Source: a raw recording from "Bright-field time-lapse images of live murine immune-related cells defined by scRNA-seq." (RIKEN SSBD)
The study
The depositors filmed single live mouse cells in bright field, then isolated each with an automated cell picker and profiled it by single-cell RNA sequencing, which gave its type. One set covers three cell lines (T cell, leukemia, hematopoietic progenitor), apparently imaged as a mixture (inferred from the file name); the other covers primary blood CD4+ T, CD8+ T and B cells.

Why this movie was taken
It is one of many recordings pairing a cell's appearance over time with its sequencing-defined type. This cell was assigned to the leukemia line. No treatment, stimulus or control is recorded; medium, temperature and substrate are unknown. Greyscale transmitted light, Nikon Ti2-E, 20x objective, one focal plane; brightness is optical contrast and depends on focus, with no fluorescent marker. 30 frames, 1 min apart, 0 to 29 min. The field is 32 x 32 µm, 0.08 µm per pixel after 4x bicubic enlargement of 100 x 100 px frames, so fine detail is limited. Contrast is fixed; no frames were dropped or averaged. The crop appears re-centred on the cell each frame (inferred), so travel across the dish cannot be read. Nobody chose it for an event; it may be uneventful.

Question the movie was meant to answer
What do the shape, outline and internal texture of this cell look like over 29 min, and do they change?

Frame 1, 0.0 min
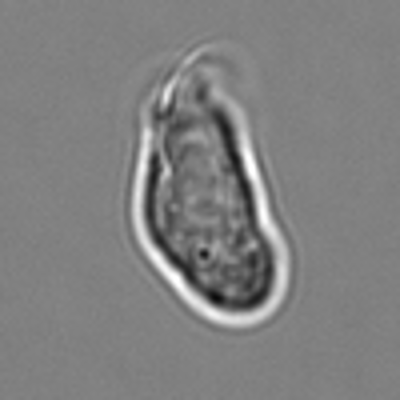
This single mouse leukemia cell is already polarised, with a thin, spread front and a thick, rounded body behind it, the arrangement a crawling leukocyte adopts. It is drawn out to about 22 µm long and roughly 10 µm wide. At one end the margin thins to a faint, curved sheet with a sharp ridge or fold along one side, probably a lamellipodium or ruffle. The flanks and opposite end carry a strong dark-and-bright rim, as expected of a thick, steep-sided body.

In other amoeboid leukocytes, branched actin pushes out the front while myosin II contracts the cortex and squeezes the rear forward. Neither protein is labelled here, so that mechanism is inferred. The smoother middle region is probably the nucleus, although its boundary is not resolved. The blunt end is packed with granular cytoplasm, probably organelles and vesicles, including one compact dark body that could be a lipid droplet or vesicle. In migrating T cells, endo-lysosomes gather at the rear in this way (PMC13503823).

The recording asks whether this shape and texture persist over 29 min without any recorded stimulus. The continuous outline and lack of blebs argue against overt death. One frame cannot show movement. The crop follows the cell, so travel has to be read against the faint fixed background, and the test of this polarity is whether the thin end leads.

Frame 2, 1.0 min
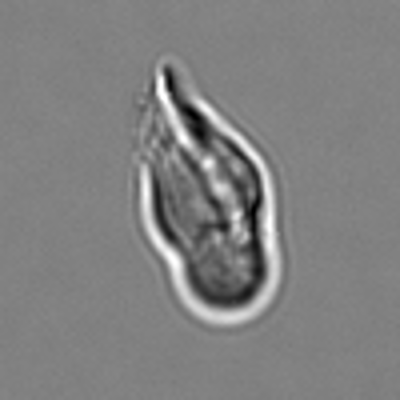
The leukemia cell has crawled about 16 µm within a minute, well over half its length, toward its thin end, so the sheet at 0 min was a leading edge. That is fast: neutrophil-like HL-60 cells average about 9 µm/min in collagen (PMC5614560). Medium flow could have added to this single step.

The front was rebuilt on the way. The broad, curved sheet has been replaced by a thick, pointed projection, with a faint, ragged veil beside it. The sheet has probably folded or retracted through rapid actin turnover, and the fine streaks could be ruffles or retraction fibres. Because this end led the advance, the point is more likely a collapsed front than a retracting tail.

The body has also gained a waist that sets off a rounded lobe about 8 µm wide at the rear, consistent with local actomyosin contraction, while overall length stays near 22 µm. The lobe now looks smoother, the compact dark body is no longer identifiable, and bright spots line an oblique ridge through the mid-body. Cytoplasm may have shifted, but rolling or a focus change could also alter this texture.

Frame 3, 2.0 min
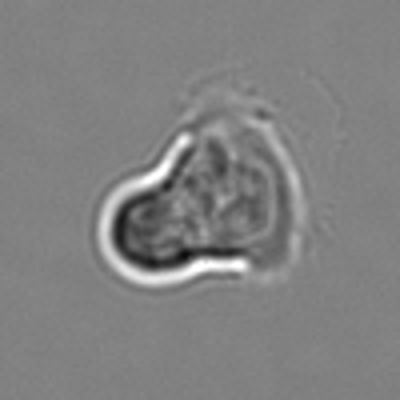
The leukemia cell has travelled another 9 µm and bent its course by about 35° toward a newly spread fan, so the new front is steering it. One end has respread within a minute, shortening the cell from about 22 to 17 µm while that end widens to roughly 14 µm. The pointed projection is gone. A smooth, convex, low-contrast sheet now runs beyond the granular cytoplasm, about 2 µm deep along one side, and it continues into a ragged veil at the corner. The loss of the strong rim there fits a thin, flattened margin. This is probably a lamellipodium built by branched actin, largely free of organelles, although flattening by adhesion could also contribute. In neutrophil-like cells, thin Arp2/3-dependent sheets likewise promote turning (PMC5614560).

Opposite the fan, a steep-sided lobe remains behind a waist, probably held by cortical contraction, and it trails. The lobe-to-fan axis has swung by more than the path has, so the front has turned ahead of the cell's course. The granules now spread through the body, and a curved line inside the fan could be the nuclear edge or the body–lamella boundary.

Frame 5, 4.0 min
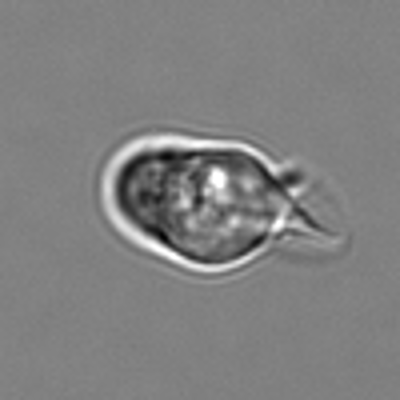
The leukemia cell is turning back on itself, and its broad fan has collapsed as it does so. Its heading swung by roughly 165° over two minutes while its speed fell from about 8 to 5 µm/min. By 3 min the flanks had regained a steep, strongly refracting rim, and a smooth crescent about 7 µm long appeared along one side, probably lamella folding back as a ruffle, although a bulge of cortex is also possible.

By 4 min the crescent has gone, and the body, about 14 by 11 µm, ends in a creased, pointed projection with a faint veil reaching some 5 µm farther. Weakened adhesion and actomyosin contraction probably outpaced actin-driven spreading, leaving only a small area of thin membrane. The bright mid-body spot could be a vesicle, even a macropinosome from the ruffle, but focusing by the thicker body could also produce it.

The thin end has now alternated twice between sheet and point while the opposite lobe stayed blunt. In the last minute, however, the cell moved roughly at right angles to the point, so this may be an old front being abandoned during the turn.

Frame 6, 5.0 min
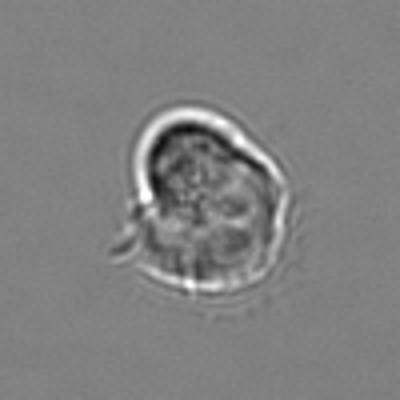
The leukemia cell has pulled in its pointed end and moved about 5 µm away from it, while flattening a different part of its margin. Its blunt lobe shifted little, so much of this displacement is the old front being withdrawn in the middle of the turn. The cell has shortened from about 20 µm including the veil to a compact body of roughly 15 by 12 µm. Half of it keeps the steep, strongly refracting rim of a thick lobe. The other half has a thinner, weaker rim, fine streaks running to the edge and a faint line just beyond it, consistent with a flattened, ruffling margin driven by actin assembly. This third spread state faces closer to the new heading than the lost point did, so the cell is probably replacing one front with another; pivoting or rolling could contribute.

A curved process about 3 µm long now projects where lobe and flattened region meet. It could be a folded remnant of the veil, a retraction fibre or a new ruffle.

The bright mid-body spot has gone as the cell flattened, which favours focusing by the thicker body over a macropinosome. Two darker oval areas in the flattened half might be nuclear lobes or vacuoles.

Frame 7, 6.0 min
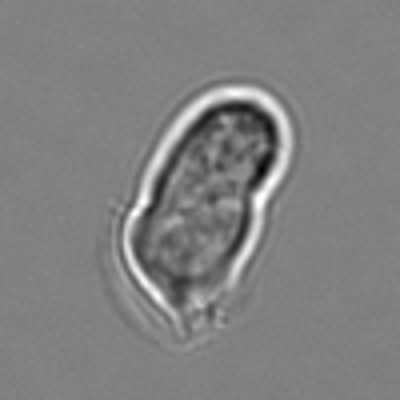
The leukemia cell has nearly paused, moving only about 3 µm, as it completes its turn and re-forms a single long axis. Its thin end now faces roughly the reverse of the direction it took at the start. It has lengthened from a compact 15 by 12 µm body to about 17 by 9 µm, with a frayed tip that brings it to roughly 21 µm. The strong refracting rim now runs along both flanks, so the flattened half has thickened and narrowed, probably as adhesion weakened and cortical actomyosin squeezed the body lengthwise. Paired shallow notches at mid-body fit a contractile constriction; a division furrow is less likely, since similar waists have come and gone.

The flattened margin has not vanished entirely: a faint arc up to 2 µm outside one flank curves round to the tip, probably residual thin lamella, and the small advance was toward this tip. The curved side process is gone, so it was transient.

Coarse granules occupy the blunt lobe, while the tapered half holds a smoother oval area, possibly the nucleus. The two dark ovals are no longer distinct, which weakens their reading as nuclear lobes or vacuoles.

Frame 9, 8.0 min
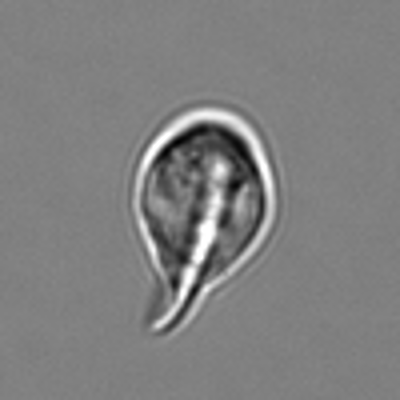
The leukemia cell has set off in its new direction, advancing about 20 µm in two minutes with its thin end in front. At 7 min, after a step of about 8 µm, a smooth sheet reached about 4 to 5 µm beyond the wide half, probably driven by branched actin, while a deepened waist narrowed the blunt lobe opposite. By 8 min the cell had covered another 12 µm, and sheet and lobe are gone, leaving a teardrop about 11 µm wide and 18 µm long. Loss of the waist argues further against division.

A bright ridge about 14 µm long now runs from a curved, tail-like tip far into the body outline. This tip points within about 20° of the line of travel, so it is the collapsed front and not a tail left behind. The sheet has probably folded into an upright ruffle or pleat, seen nearly edge-on across the cell, echoing the oblique ridge at 1 min. Tipping of the cell could also hide the lobe.

The paired dark ovals returned at 7 min within a smoother area, so they could be nucleoli or nuclear lobes. The ridge now obscures that region.

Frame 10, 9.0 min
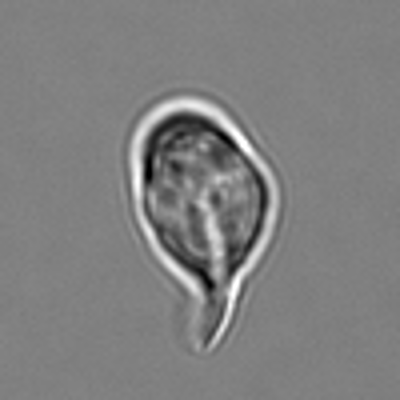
The leukemia cell has slowed from about 12 to 4 µm/min while drawing its narrow leading end into a distinct, tail-like strip and partly undoing its long fold. The ridge inside the body outline has dimmed and shortened from roughly 10 to 7 µm, and it still runs into the neck. This continuity favours a pleat in the surface membrane over an internal organelle, and its retreat suggests the pleat is flattening or being pulled toward the tip. A change in tilt or focus could also weaken it.

The strip is cupped and about 5 µm long, with one sharp edge and one faint, veil-like edge, so it is probably a thin sheet rolled along its length. It still points forward of the advancing body, which argues against a trailing uropod. The whole cell has lengthened from about 18 to 20 µm, with no renewed fan, and the neck probably reflects cortical contraction. The slower step would fit a front with little flattened lamella to grip the substrate, although adhesion is not visible.

With the ridge weaker, granules show again in the blunt end. Small dark spots flank the ridge's inner tip, but I cannot match them confidently to the earlier paired ovals.

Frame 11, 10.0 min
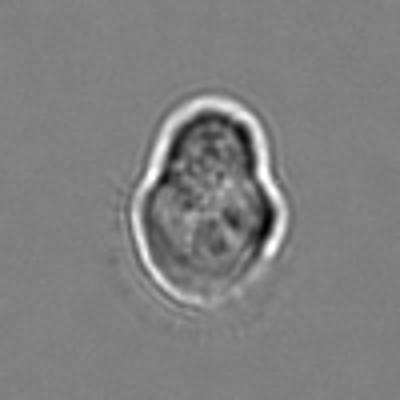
The leukemia cell has reopened its narrow front into a broad one and advanced about 10 µm the same way within a minute. The cell has shortened from about 20 to 17 µm, and its leading half is now a broad, rounded region about 12 µm wide. Its rim is thinner and partly broken at the far margin, and a faint fringe with fine radial streaks lies about 2 µm beyond. This is probably thin lamella with small ruffles or fibres, driven by actin assembly, although optical fringing may contribute. The unchanged heading shows that strip and fan were two states of one front, which makes a flip unlikely.

At the rear, the blunt lobe has narrowed to about 8 µm behind a renewed waist, consistent with cortical contraction pushing cytoplasm into the spreading half. The long ridge has gone with the strip, as expected of a membrane pleat that opened out. Fine granules now fill the lobe and waist, while dark spots lie in the smoother half, possibly nucleoli within the nucleus.

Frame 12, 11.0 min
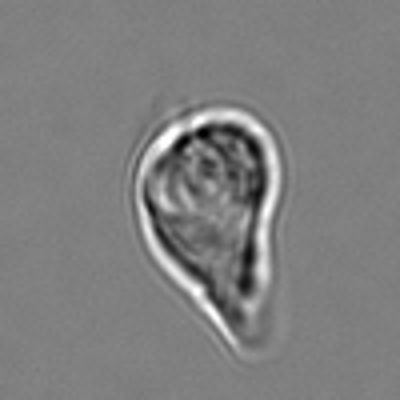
The leukemia cell has taken a long step of about 13 µm, obliquely forward, while pulling in its broad front and stretching from about 17 to 20 µm. It has returned to a teardrop within a minute, tapered end leading. Steep, strongly refracting flanks now converge on a narrow tip, so the thin margin has thickened and narrowed, probably as adhesion weakened and cortical actomyosin contracted. A smooth, faint sheet up to about 2 µm deep still caps one side of the tip, the side toward which the cell moved, suggesting that a little lamella survived or has begun to regrow.

The waist has gone and the blunt rear has widened from about 8 to 11 µm. Contraction of the spread half probably pushed cytoplasm back into the lobe, reversing the shift inferred at 10 min; continued travel in the same general direction makes an end-over-end flip less likely. The dark spots of the wide half are no longer distinct there, while similar spots lie in the blunt end, but I cannot match them.

Curved, parallel bands replace the fine granules in the blunt end; they could be surface wrinkles or nuclear folds, though a focus change could contribute.

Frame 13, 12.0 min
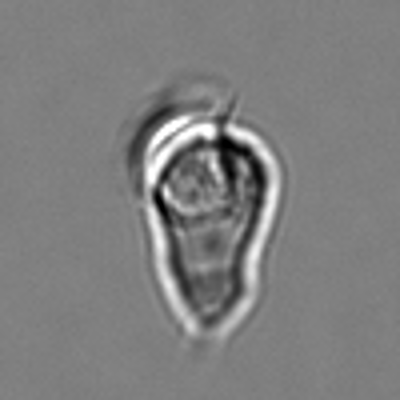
The leukemia cell has raised a sheet at its blunt rear while still moving about 7 µm with its tapered end forward, so this activity did not make a new front in this interval. The curved sheet reaches up to about 4 µm beyond the wide lobe, backed by a doubled bright rim that suggests a steep fold or ruffle. It lies almost opposite the line of travel. New branched actin could have built it, but slack membrane gathered at the rear is also possible. A faint fringe there at 11 min may have been its start. Meanwhile the leading tip has become blunt and steep-sided as its lamella shrank to a wisp, and the main body has shortened to about 17 µm.

The granules remain in the wide half and the smooth region with a diffuse dark spot in the tapered half, which argues against a flip.

A dark ridge about 7 µm long runs from a small spike into the lobe, probably another membrane pleat. Beside it, a rounded, granular area could be an organelle cluster or part of the nucleus.

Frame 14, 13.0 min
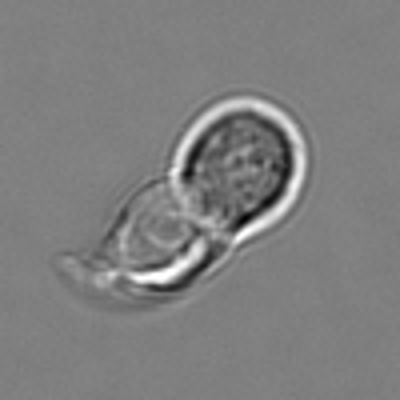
The leukemia cell has moved about 10 µm farther with a thin half leading and a rounded lobe behind, its two most distinct regions so far. The steep-sided lobe is about 10 µm wide. Overall length has grown from about 17 µm for the 12 min main body to roughly 23 µm, including the faint sheet. The weak rim along one flank of the spread half fits strong flattening, probably by actin-driven spreading, while the narrowed junction suggests cortical contraction holding most of the cytoplasm in the lobe.

A steep ridge about 8 µm long follows the other flank, with a faint sheet beyond it, probably lamella folded upright as a ruffle.

The sheet and spike at the rear have vanished without redirecting the cell. They were therefore brief, and the cell kept its polarity; its thin half has only angled to one side of the path.

Granules fill the lobe, whereas the spread half is smooth with concentric arcs. These could be a flattened nuclear edge or membrane folds; with this half so thin, my placement of the nucleus there is less secure.

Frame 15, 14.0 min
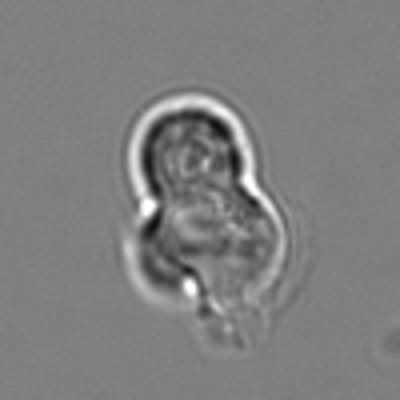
The leukemia cell has slowed to about 4 µm/min while swinging its front to a new angle and refilling its thin half with cytoplasm. That half has widened to about 13 µm and now holds granules and dark patches, while the blunt lobe has narrowed slightly. The sharp lobe boundary has become an open waist about 8 µm wide, so cortical contraction around the lobe probably pushed its contents through. A change in tilt could also redistribute this texture. The short step ran well to one side of the direction in which the thin half had pointed at 13 min, so that protrusion was not followed and the cell probably chose a new front.

The long upright ridge has gone. A cupped, steep-edged fold about 5 µm long now bulges from one flank between two bright notches, probably the same ruffle curling inward or a new lateral protrusion. A ragged veil extends about 4 µm past the far end, and faint arcs lie outside the opposite flank, consistent with lamella retracting in places and spreading in others.

The lobe now shows a ring about 3 µm across, resembling the arcs previously seen in the spread half. The nucleus may have shifted, but surface folds could look similar, so its position remains unresolved.

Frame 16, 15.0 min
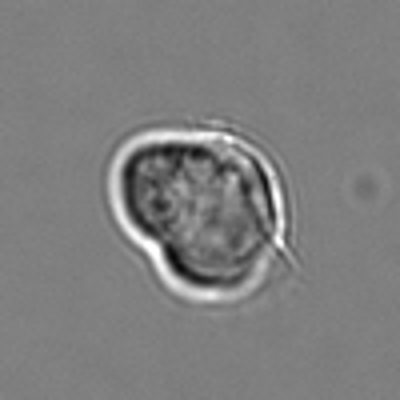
The leukemia cell has surged about 12 µm toward its frayed end and contracted into a compact, thicker body, shortening from about 20 µm including the veil to roughly 15 µm. The body has therefore moved up to and over its front, and the veil did not simply retract into a stationary cell. A strong refracting rim now surrounds most of the cell, so the spread half has rounded up, probably as adhesion weakened and cortical actomyosin contracted. This extends the refilling inferred at 14 min, although the axis has swung again and tilt could contribute. Only a shallow notch remains of the waist.

The surface has kept one fold. A straight line bounds a smooth crescent about 8 µm long along one flank and continues past the outline as a spike of about 3 µm. This continuity suggests lamella folded against the body, with its edge or a retraction fibre trailing free. The cupped fold has gone from its former flank, but I cannot tell whether it became this crescent.

Granules fill the cell, and the lobe's ring is no longer distinct. A dark spot about 1 µm across there could be a vesicle, so the nucleus remains unplaced.

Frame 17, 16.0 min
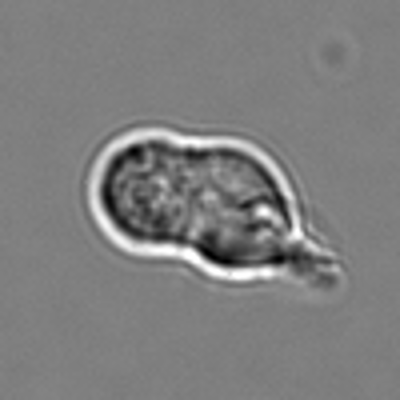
The leukemia cell has advanced another 11 µm, stretching out of its compact state and gathering thin membrane into a ragged, tail-like tip on its forward side. The main body lengthened from about 15 to 17 µm, and the tip adds roughly 5 µm. Thick, strongly refracting flanks with shallow paired notches fit cortical actomyosin squeezing the cell lengthwise, while the blunt lobe behind stays about 10 µm wide.

The tip emerges near the former spike and has two blunt prongs within a faint veil. The spike was therefore probably the edge of a larger folded sheet, which makes an isolated retraction fibre less likely. The tip lies about 50° to one side of the line of travel but ahead of the body, so it was not left behind by a body pulling away; actin assembly or unfolding could have extended it.

The smooth flank crescent has gone. Instead, curved dark lines frame two bright patches just inside the tip's base, probably pleats converging on the neck, although macropinosomes could look similar. Granules crowd the blunt lobe and the leading half is smoother, but the lobe's single dark spot is no longer distinct, and the nucleus remains unplaced.

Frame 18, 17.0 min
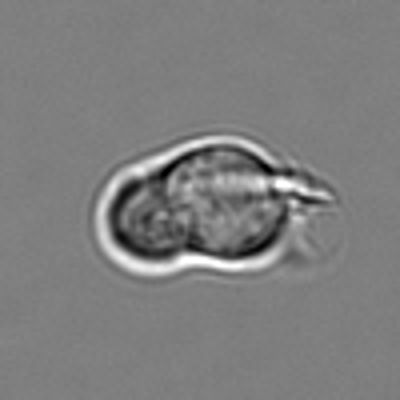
The leukemia cell has kept up its pace, moving about 11 µm and turning toward its pointed end as it reopens part of that end into a thin sheet and draws the rest into a sharp fold. The two blunt prongs have become a bright, steep spike about 4 µm long. Beside it, fine streaks fan out to a faint curved edge some 4 µm from the body, probably lamella respreading through actin assembly, though it could be old veil unfolding. This patch lies on the side toward which the cell moved.

The spike continues as a bright band about 4 to 5 µm into the body outline, replacing the two bright patches. This favours membrane pleats over macropinosomes at 16 min, and repeats the arrangement seen at 8 min, again at the leading end.

The body has shortened from about 17 to 15.5 µm, and the blunt rear lobe has narrowed from about 10 to 8 µm behind a deeper, lopsided waist. Cortical contraction has probably pushed cytoplasm into the leading half, now the wider one, although tilt could contribute. That half looks rounded and finely textured and might hold the nucleus, but no boundary is resolved.

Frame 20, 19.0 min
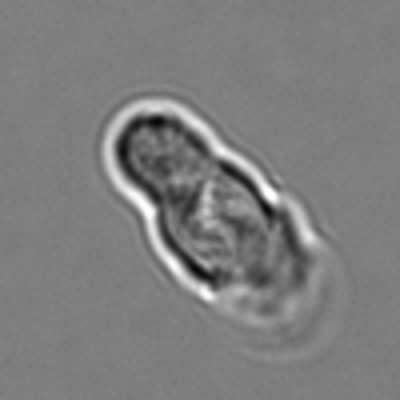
The leukemia cell has run about 23 µm in two minutes, first gathering its leading end into a long fold and then opening it into a broad lamella. At 18 min it had stretched to about 23 µm, with a hooked, tail-like tip roughly 6 µm long and a bright ridge and parallel dark lines running from the tip well into the wide half. The tip points within about 35° of the path both before and after, so it is a folded front. Lines converging on it fit surface membrane pleated under tension, and only a small patch of thin sheet remained beside it, so the respreading I inferred at 17 min did not hold.

By 19 min the fold is gone. A rounded, weakly refracting end has replaced it, with faint arcs about 2 to 3 µm beyond, probably actin-driven spreading of the unfolded membrane, and the cell's axis has swung into line with its heading. Dark patches extend into this end, so some cytoplasm has probably followed. Tilt could contribute.

The granular lobe stays about 8 µm wide behind a waist, supporting a lasting blunt rear. A short bright streak near the waist could be a remnant pleat or a nuclear fold.

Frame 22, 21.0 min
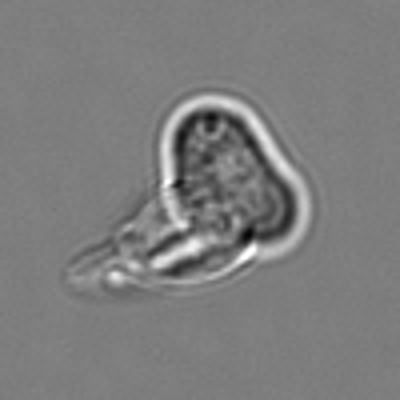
The leukemia cell has slowed from about 10 to 4 µm/min as it abandoned its broad fan and reorganised thin membrane along a flank. By 20 min it had advanced in the direction of the fan, which then collapsed into a steep-edged margin, probably through weakened adhesion and cortical contraction, while a small frayed veil appeared beside the wide half. By 21 min a sheet-like tail about 10 µm long extends sideways from a compact, thick body of roughly 13 by 11 µm, so the cell is now bent.

A pleat about 5 µm long pointed toward the veil at 20 min, and a similar bright band now runs into the tail. The veil has probably enlarged as membrane unfolded or actin pushed it out, though cytoplasm withdrawing from part of the wide half could also expose thin membrane.

The former fan side is now a smooth, rounded bulge, and the waist has opened, suggesting that cytoplasm was redistributed. The blunt pole still lies behind. The course has bent partly toward the side tail, so this may be a bid for a new front, but the small step leaves that open. A dark spot with a bright halo at the blunt pole could be a vesicle or lipid droplet.

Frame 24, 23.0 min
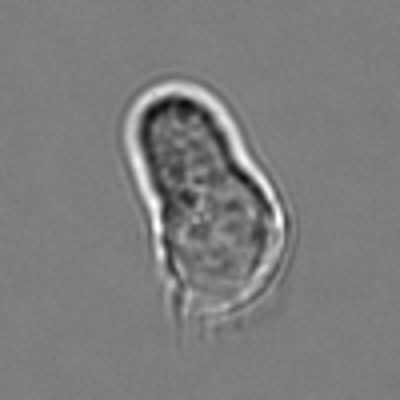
The leukemia cell has taken back its long side tail without following it, spread into a fan, and stretched again, while creeping only about 4 µm each minute. It moved roughly at right angles to the former tail, so that protrusion did not become a lasting front. By 22 min the tail and its bright band had gone, leaving fine fibres about 5 µm long on that side, probably retraction fibres or scraps of veil. The body was about 15 by 13 µm, its wide half now weakly rimmed and bordered by a steep arc and an angular side fold. This fits actin-driven spreading with ruffles at the edge, using membrane released from the tail.

By 23 min the body is about 19 µm long. A thick lobe about 8 µm wide has lengthened behind a shallow waist, probably because cortical contraction has narrowed the cell. The wide half keeps thin, layered margins and frayed streaks, so its spreading has only partly reversed.

The blunt pole held nearly the same direction throughout and stayed at the rear, which supports lasting polarity. A dark mid-body spot, probably a vesicle, appears at both 22 and 23 min, but I cannot match it to the earlier polar spot.

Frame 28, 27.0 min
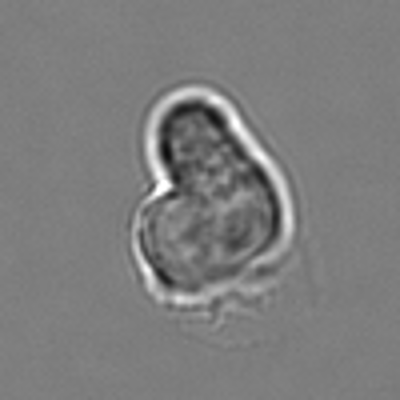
The leukemia cell has stopped travelling, ending about 1 µm from where it was four minutes earlier, yet it has gone on rebuilding its front. At 24 min a smooth, curved sheet and a ragged veil lay beyond the wide half. By 25 min the sheet had swept round its end, reaching about 5 µm out, probably a lamellipodium whose active edge was moving laterally. By 26 min little sheet was left, and the end was ruffled. Protrusion and net advance are therefore uncoupled; perhaps the sheet failed to grip, or the rear was held fast.

At 27 min a rounded, thin-rimmed bulge meets the lobe at a sharp notch. Cytoplasm has probably filled spreading membrane there, perhaps squeezed forward by cortical contraction; a broad bleb is possible. A creased fringe and faint veil remain at the front.

The blunt lobe kept its direction although the cell was not moving, so polarity outlasted locomotion. Granules fill lobe and waist, while the wide half is smoother, with concentric arcs at 26 min and two diffuse dark patches at 27 min. This modestly favours a nucleus there, the usual nucleus-forward arrangement of fast leukocytes (PMC12307229), though folds could contribute.

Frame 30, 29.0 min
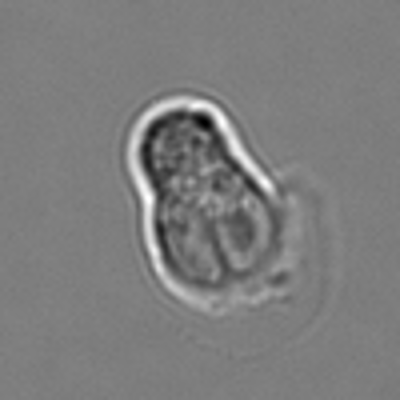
The leukemia cell stays in place, shifting about 2 µm a minute with almost no net gain, while it withdraws its side bulge and moves its thin front to the opposite flank. At 28 min the bulge persisted and a second, weakly rimmed shoulder appeared opposite, widening this half to about 14 µm; spreading on both sides makes an isolated bleb less likely. By 29 min the bulge's flank is steep and the half only about 11 µm wide, probably through cortical contraction. A smooth lamella, probably driven by branched actin, now reaches about 4 µm beyond the other flank and end.

A dark cleft about 5 µm long now separates two smooth ovals, one with a dark centre. Paired regions from 27 min onward strengthen the case for an indented or lobed nucleus with a nucleolus, though a surface pleat could look similar.

Over 29 min, this cell repeatedly rebuilt its thin membrane while usually keeping a granular blunt lobe behind. It travelled nearly 200 µm in the first 23 min, mostly thin end first and ending some 130 µm from its start, and then stalled while still spreading. It neither divided nor showed overt death.

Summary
A crawling leukocyte balances actin-driven spreading at the front against adhesion and myosin contraction, which narrow the body and pull up the rear. Neither protein is labelled here, so this mechanism is inferred. The leukemia cell was polarised at 0 min, with a thin sheet opposite a thick, granular lobe, and it moved about 16 µm toward the sheet in the first minute. It slowed and made a U-turn between 2 and 6 min, then ran the other way at roughly 4 to 13 µm/min until about 20 min. It slowed to about 4 µm/min by 21 min and stalled from 23 min. The thin end usually led, whether spread as a sheet (2, 7, 10, 13 and 19 min) or folded into a spike or tail-like strip (8, 9, 17 and 18 min); the exceptions were the U-turn and brief redirections at 13–14 and 21–22 min. A sheet raised at the rear at 12 min did not redirect it. Waists came and went as cytoplasm apparently shifted between the halves. During the stall the lobe held its direction while thin membrane kept moving around the other half, ending as a lamella along one flank at 29 min.

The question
The movie answers the question clearly for shape and outline, and only partly for internal texture. The cell changed almost every minute, from compact (5 and 15 min) to drawn out with a folded tip (18 min), and from a thick, steep margin to a thin sheet (compare 6 with 29 min). These changes accompanied locomotion: the path was nearly 200 µm in 23 min, about 130 µm net, read against the fixed background because the crop follows the cell. By the same reading, a rounded leukemia cell on another plate stayed almost still. A progenitor cell on this plate drifted in the same overall direction, though its minute-by-minute steps did not match, so steady flow or a shared cue may have added to the travel. Flow alone would not explain the opposite start, the usually leading thin end or the stall. Granules often filled the blunt lobe while the other half was smoother (0, 6 and 29 min), but this pattern was interrupted at 12, 14 and 15 min. One focal plane cannot separate moving organelles from tilt or surface folds, and the nucleus was never securely outlined. The cell did not divide or show overt death.

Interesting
1. The cell stopped at about 23 min but went on spreading and collapsing. Its sheets may have lost grip, or its rear may have stuck. I am confident of the stall, not of its cause. Imaging F-actin, myosin II and adhesion contacts before and after such a stop, on defined substrates, would test it. Arp2/3 inhibition would also test whether the sheets steer this cell, since in neutrophil-like cells it slows travel and reduces turning (PMC5614560).

2. Membrane seemed to be stored in pleats and reused: the long ridges at 8–9 and 18 min vanished as the thin end spread at 10 and 19 min. Another reading is that some ridges were newborn sheets, because neutrophil-like cells raise free-standing lamellae from linear ridges on their surface (PMC5614560). Confidence is moderate, because tilt could hide a fold. A membrane dye with fast volumetric imaging could follow ridge area against sheet area.

3. A cleft divided two smooth ovals ahead of the granular rear at 29 min. This could be an indented nucleus, carried forward with organelles behind as in other fast leukocytes (PMC12307229, PMC13503823). Confidence is low to moderate, as a surface pleat could look similar. A live DNA dye with a nuclear-envelope marker would decide, and comparing many cells with their sequencing profiles would test any link to cell state.

